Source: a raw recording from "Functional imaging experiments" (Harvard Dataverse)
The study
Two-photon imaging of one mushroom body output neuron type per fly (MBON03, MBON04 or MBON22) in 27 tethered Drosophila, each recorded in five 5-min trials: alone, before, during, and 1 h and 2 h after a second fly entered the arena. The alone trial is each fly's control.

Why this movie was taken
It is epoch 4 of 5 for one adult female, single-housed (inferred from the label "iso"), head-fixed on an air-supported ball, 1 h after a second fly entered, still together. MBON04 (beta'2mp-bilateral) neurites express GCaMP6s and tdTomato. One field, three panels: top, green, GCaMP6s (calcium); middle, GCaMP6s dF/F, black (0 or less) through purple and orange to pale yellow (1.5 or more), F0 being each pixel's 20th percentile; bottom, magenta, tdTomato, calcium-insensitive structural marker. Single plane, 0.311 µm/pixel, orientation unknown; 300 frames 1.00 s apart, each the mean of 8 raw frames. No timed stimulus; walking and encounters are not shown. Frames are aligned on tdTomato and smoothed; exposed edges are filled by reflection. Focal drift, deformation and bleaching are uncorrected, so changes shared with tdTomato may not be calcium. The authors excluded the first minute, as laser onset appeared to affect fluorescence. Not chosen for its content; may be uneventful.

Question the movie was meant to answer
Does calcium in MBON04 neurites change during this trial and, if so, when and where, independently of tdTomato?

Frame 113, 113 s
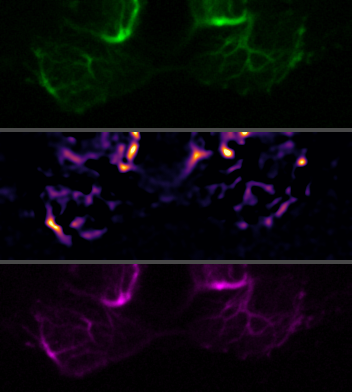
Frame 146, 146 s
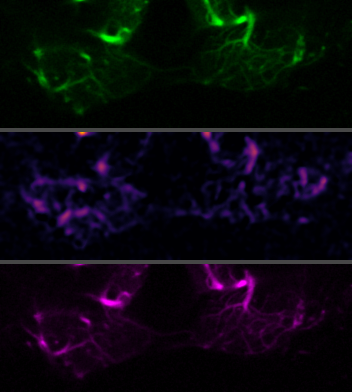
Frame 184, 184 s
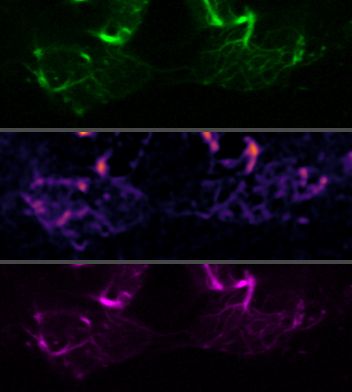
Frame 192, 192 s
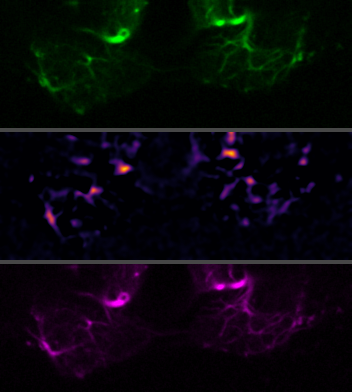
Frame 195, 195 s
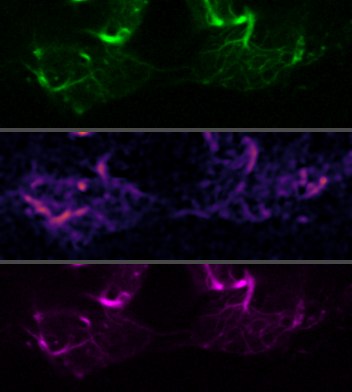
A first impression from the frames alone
Calcium rises as the brain returns from a displacement. Seen: at 103, 195, 206, 259 and 283 s, shortly after displacements, a smooth elevation fills both arbors and the V, while the preceding usual-position frames (for example 112, 188 and 248 s) are near baseline. The notes measured 25-45% rises in the V at the stronger returns, with tdTomato changing by a few per cent. Inference: motor-related input, feedback from the movement or a change of state may drive MBON04 as a movement ends. Against this, rises also occur without displacement (156, 184 and 266 s), and the same fly's alone trial showed no such effect after five brief displacements. Rebound from a chance low could account for part of it.

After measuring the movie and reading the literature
Memory-output neuron brightens after brief brain movements
In one recording from one fly, the calcium-linked signal of a memory-related output neuron was higher after all thirteen brief brain movements, clearly so after eight, but the link was not established in the same fly's four other recordings, and its cause was not seen.

Three tests that this claim needs could not be run: a calcium-insensitive green control, other flies, and behaviour filmed in time with these frames. One that was run came out partly against it: removing tdTomato image components cuts the mean rise from 0.12 to 0.045, positive at 9 of 13 events.

MBON04 carries output from the beta'2 zone of the mushroom body. In this trial the brain repeatedly jumps to one displaced pose and back. After the excluded first minute there are 13 such events. The GCaMP6s/tdTomato ratio in the lateral V is higher afterwards at 13 of 13, but by more than 0.05 at only 8. Both arbors rise by about half as much (11 of 13 each); stalks and tdTomato barely change. Level-matched times give no rise, slope-matched times give 0.03 against 0.15, and circular shifts with displaced frames masked never reach the observed value (p = 0.004). The timing association is therefore real in this trial.

Much of the rise is recovery. The ratio had fallen before 11 of 13 events, and the size depends on how low it was (r = -0.79). Seven of 18 rises have no displacement.

Could the imaging have made it? Alignment, smoothing and averaging over 1 s could mix displaced and usual positions within a frame, but the rise lasts several seconds in undisplaced frames, and I used the ratio, not the displayed dF/F. A single plane leaves residual focus possible. Against focus: stalk-based correction leaves 0.093, frames with the most similar tdTomato image leave 0.09, and the displaced plane itself changes the ratio by 0.006. For it: the full-image correction above. Red follows green slightly from frame to frame (slope 0.16), which could be leak or jitter, so that correction may remove calcium. I lean to calcium, without proof.

That displacement or its end causes the rise is not supported. Onset is in the displaced second or the next. The fly's four other trials do not establish the effect: same-kind events give 6 of 9 positive, mean 0.04, and late 'during' repeated displacement goes mostly with a low ratio. The difference between trials is weak (p = 0.04) and unplanned. A 12 s rhythm is marginal.

A shared motor or behavioural state is the simplest link, and is inferred. The nearest paper opened, PMC10168698, shows brain-wide activity during walking; left as new is only this time-locking in MBON04, in one trial of one fly. No source paper was found.

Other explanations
1) Residual focus or plane difference after return, about 25%. For: tdTomato image components predict the ratio (blocked CV R2 0.51 against 0.26 for time alone) and removing them leaves +0.045 (9/13); the green/red ratio differs across the arbor (SD 0.16). Against: stalk-region components leave +0.093 (12/13); same-plane frames leave +0.09; the displaced plane itself changes the V ratio by +0.006 on average. Frame-to-frame red follows green with slope 0.16 (r 0.47), which could be leak of green into red or shared focus jitter, so the components may absorb calcium; this is not resolved.

2) Rebound from a preceding low, about 10% as the whole account. For: r = -0.79 with preceding level; the ratio falls before 11/13. Against: matched lows give +0.03, not +0.15. It explains part of the size.

3) Movement or its end drives MBON04 (first reader), about 10%. Onset falls in the displaced frame or the next; at 1 s per frame start, end, cause and correlate cannot be separated. The other trials do not support a fixed response to displacement.

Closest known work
Nearest: PMC10168698 (opened in passages): whole-brain calcium rises with walking, and dopaminergic mushroom body neurons are cited as walk-correlated. Same: movement-linked spontaneous activity including mushroom body regions. Differs: measured behaviour, regional or class signals, activity tied to walking and not its start or end; no MBON04 and no brain-displacement trigger in the passages read. What is left as new: only the time-locking of MBON04 signal to focal-plane displacement, in one trial.

PMC10076225 (opened in passages): ascending neurons carry walking, resting, grooming and proboscis-extension states to the brain, mainly AVLP and GNG. A possible route, but not MBON04.

PMC8354444 (opened in passages): a model; cites dopamine neuron fluctuations tied to transitions between movement and quiescence. No MBON imaging.

PMC4416108 (opened in passages): MBON-beta'2mp in odour memory; nothing on spontaneous or movement-linked activity in the passages read.

PMC6986700 (opened, search terms not matched; abstract): MBON activation inhibits proboscis extension; a different question. Two recalled papers on movement in mushroom body dopamine pathways could not be opened by guessed ids, so direct precedent may have been missed.

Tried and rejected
A true 12 s rhythm: marginal here, and at other lags and not beyond AR(1) surrogates in the other trials, so not claimed. Depth of displacement as predictor of the rise: r = -0.40, the wrong sign. Continuous motion against ratio slope: r = 0.42 at 1 s lag here, at most 0.17 in alone and 2 h, none in during or before. Looser events (projection above 0.3, 19 onsets) also gave some zero or negative changes. Bleaching or slow drift: rejected by detrending and near-flat stalk ratio. The claim that the rise marks the return: not resolvable at 1 s per frame. The last literature search was refused at the limit; a guessed paper id opened an unrelated paper.

